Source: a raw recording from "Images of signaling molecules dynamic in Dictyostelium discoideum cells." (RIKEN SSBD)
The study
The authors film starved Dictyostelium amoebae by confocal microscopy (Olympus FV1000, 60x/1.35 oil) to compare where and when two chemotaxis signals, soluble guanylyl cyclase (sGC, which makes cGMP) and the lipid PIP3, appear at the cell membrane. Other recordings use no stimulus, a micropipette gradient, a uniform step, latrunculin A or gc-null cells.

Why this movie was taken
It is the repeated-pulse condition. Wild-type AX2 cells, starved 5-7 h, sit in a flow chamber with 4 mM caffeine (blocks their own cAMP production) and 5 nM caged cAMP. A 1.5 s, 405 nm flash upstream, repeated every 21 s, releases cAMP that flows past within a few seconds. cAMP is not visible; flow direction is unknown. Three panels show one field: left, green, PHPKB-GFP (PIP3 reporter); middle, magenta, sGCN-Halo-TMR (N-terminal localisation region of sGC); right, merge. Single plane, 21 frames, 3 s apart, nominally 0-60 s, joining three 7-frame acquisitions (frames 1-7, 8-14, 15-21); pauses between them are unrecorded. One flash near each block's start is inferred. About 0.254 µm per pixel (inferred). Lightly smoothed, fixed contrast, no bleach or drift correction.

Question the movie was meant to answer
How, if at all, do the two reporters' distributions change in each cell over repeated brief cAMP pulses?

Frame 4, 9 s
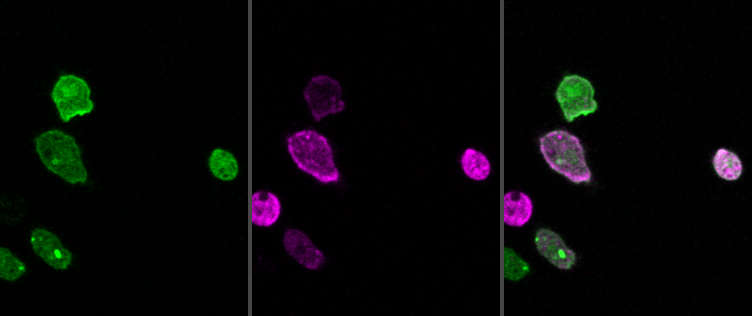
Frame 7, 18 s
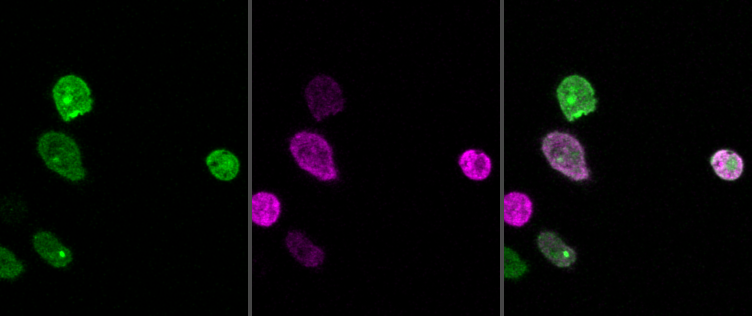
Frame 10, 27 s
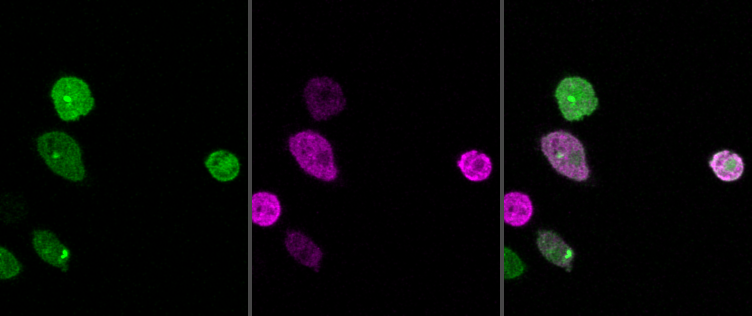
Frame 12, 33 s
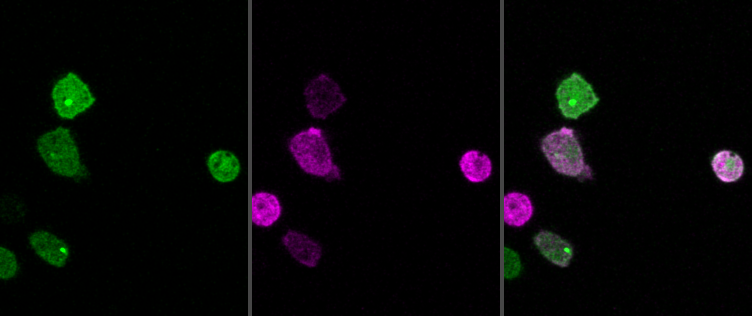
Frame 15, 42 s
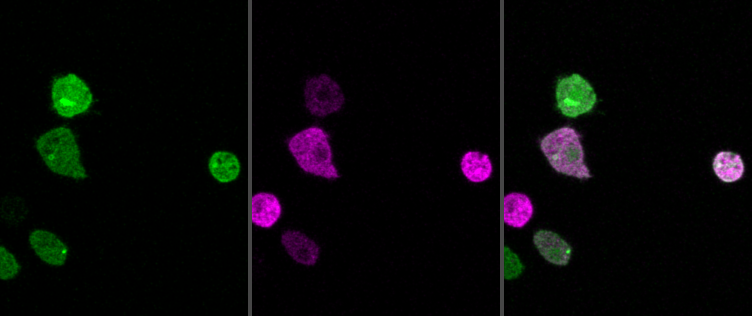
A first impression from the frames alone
SGCN responds strong, partial, strong, while PHPKB responds strong, barely, modest. Seen: both reporters form clear rims at 9-15 s. At 33-39 s sGCN is partial and PHPKB nearly absent. At 54-57 s sGCN again rims most of both cells, while PHPKB gains less than half of its first increase. The two cells agree despite very different expression. Established: a longer refractory period for PI3K (about 60 s) than for sGC (10-20 s) has been reported (PMC10933043). Inference: sGC docking can follow pulses that the PI3K branch filters out. The sGCN dip and recovery is not simple progressive desensitisation. It could be alternation caused by stimulating inside a relative refractory period, or a smaller second dose.

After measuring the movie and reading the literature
One chemotaxis signal recovers faster in two cells
After three quick puffs of attractant, two neighbouring amoebae in one movie brought a signalling protein (the sGC anchor) back to the cell edge at full strength by the third puff, while the marker for the lipid signal PIP3 came back only partly, which fits published reports that the lipid pathway needs longer to recover.

What cannot be tested comes first. cAMP dose, flash times and the cells' earlier history are not recorded, and no other movie offered has repeated pulses. The claim rests on two of six cells in one recording.

In those two neighbours the first reader saw correctly. The first pulse brings both reporters to the rim. At the second, the sGCN rim is incomplete and PHPKB is nearly absent. At the third, sGCN matches its first response (0.99 and 1.11 times) while PHPKB reaches 0.37 and 0.54. The difference between reporters at pulse 3 is clear within each cell; at pulse 2 it is clear only in the upper one. 'Less than half' for PHPKB is secure only in the upper cell. The images agree.

Much does not generalise. The lower-left cell follows the pulses with sGCN, declining mildly without recovery, and its PHPKB drops only in block 2. An edge cell's PHPKB declines without return. The right and left cells are not convincingly pulse-locked. The middle cell's second sGCN response is a single patch on a new protrusion, as strong there as at pulse 1 and almost absent elsewhere. The upper cell was partly docked before the first pulse, and its cytosolic sGCN loss at pulse 2 is undiminished, though summed in-plane signal falls then too, so focus may contribute.

The best explanation for the third-pulse dissociation is slower recovery of the PIP3 branch, about 60% likely for these cells. This is inferred; no mechanism was tested. It needs the two reporters to rise with dose, so that a pulse restoring sGCN should also have restored PHPKB. The review PMC10933043 already gives about 60 s for PI3K and 10-20 s for sGC, and two-pulse Ras data are still incomplete at 52 s. What is left is the set of amplitudes in two cells. The sGCN dip has no committed cause: relative refractoriness, weaker dose, and pseudopod state or focus are about equally likely. Three pulses cannot show alternation.

Could the data handling have made it? Smoothing, gamma, crosstalk, saturation, bleaching and block joining do not explain the pattern. Single-plane imaging could have altered the depth of the second response, and an unrecorded pause could change the intervals, although no jump is seen at the joins.

The probable source, Tanabe et al. 2018, was not readable. The finding is real but narrow and mainly expected. A useful test is six or more logged pulses with a tracer dye, many cells starting from rest, and swapped fluorophores.

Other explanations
1. Smaller second dose plus slow PIP3 recovery (about 30%). For: both reporters are lowest at pulse 2 in both neighbours. Against, weakly: sGCN drop in the lower-left cell is only slightly smaller at pulse 2 (0.115 against 0.143), and upper-cell cytosolic loss is undiminished, but the latter may be a focus effect.
2. Dose alone, no history (about 5%). Against: reporters dissociate at pulse 3. A change in pulse duration or a non-monotonic response could rescue it; untested.
3. Progressive loss of the PIP3 response (desensitisation) rather than refractoriness (about 15%). For: edge-cell PHPKB 0.066/0.036/0.006. Against: PHPKB rises again from pulse 2 to 3 in both main cells in all 36 settings.
4. True alternation of sGC docking (about 8%). For: strong-weak-strong rims in 2 cells. Against: three pulses only; the third sGCN responder declines instead.
5. Pseudopod patch in the middle cell at frames 12-14 (about 30% for that cell's pulse-2 sGCN). For: confined to the top protrusion. Against: same frame as the upper cell's response.
6. Focus or out-of-plane signal. Not excluded for cytosolic depth at pulse 2 (summed signal 0.81-0.86); it does not explain rim/cytosol dissociation between channels imaged together.
7. Bleaching, splice, crosstalk, gamma: tested, not supported.

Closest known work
Nearest opened: PMC10933043 (review, passages read). Same: two branches with different refractory periods. Different: no three-pulse amplitudes in the passages read. Left over here: amplitudes at three pulses in two cells, and a spatially incomplete second sGCN rim.
PMC4859573 (opened, passages): simulates and shows two-pulse data from Huang 2013; the second Ras response grows with interval and is still weaker at 52 s. Same recovery logic as PHPKB; differs in reading Ras, two stimuli, 1 uM for 2 s in the simulation, no sGC.
PMC3838899 (Huang 2013): could not be opened.
PMC8415421 (opened, passages): single 2 s flow pulses, Ras rim peak at 6-9 s; no repeats found in the passages read.
PMC4938087 (opened, passages): cAMP relay; not close. PMC13696953 (opened, passages): calcium; no refractory match. PMC11829771 (abstract opening only): cAMP frequency and a transcription factor; different output.

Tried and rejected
Local refractoriness by sector correlation, pulse 1 with pulse 2: 0.21 (upper) and -0.30 (middle), neither distinct from rotated controls. Other cells as replicates: tested by within-block rotation; one further sGCN responder, without the dip-and-recovery, and none with the PHPKB pattern. My earlier statement that the third cell is equal at all pulses was too strong: 0.143/0.115/0.092, and its troughs include frame 14. My earlier statement that the edge cell is not pulse-locked was wrong for PHPKB by this test (p=0.026, uncorrected). Latency lengthening: sGCN trough moves from block frame 4 to 5, but those frames are nearly equal in block 1; not claimed at 3 s sampling. Own-block baselines: gave upper-cell sGCN 3/1 of 2.08 because frames 1-2 were not at rest; a common rest baseline was used instead.

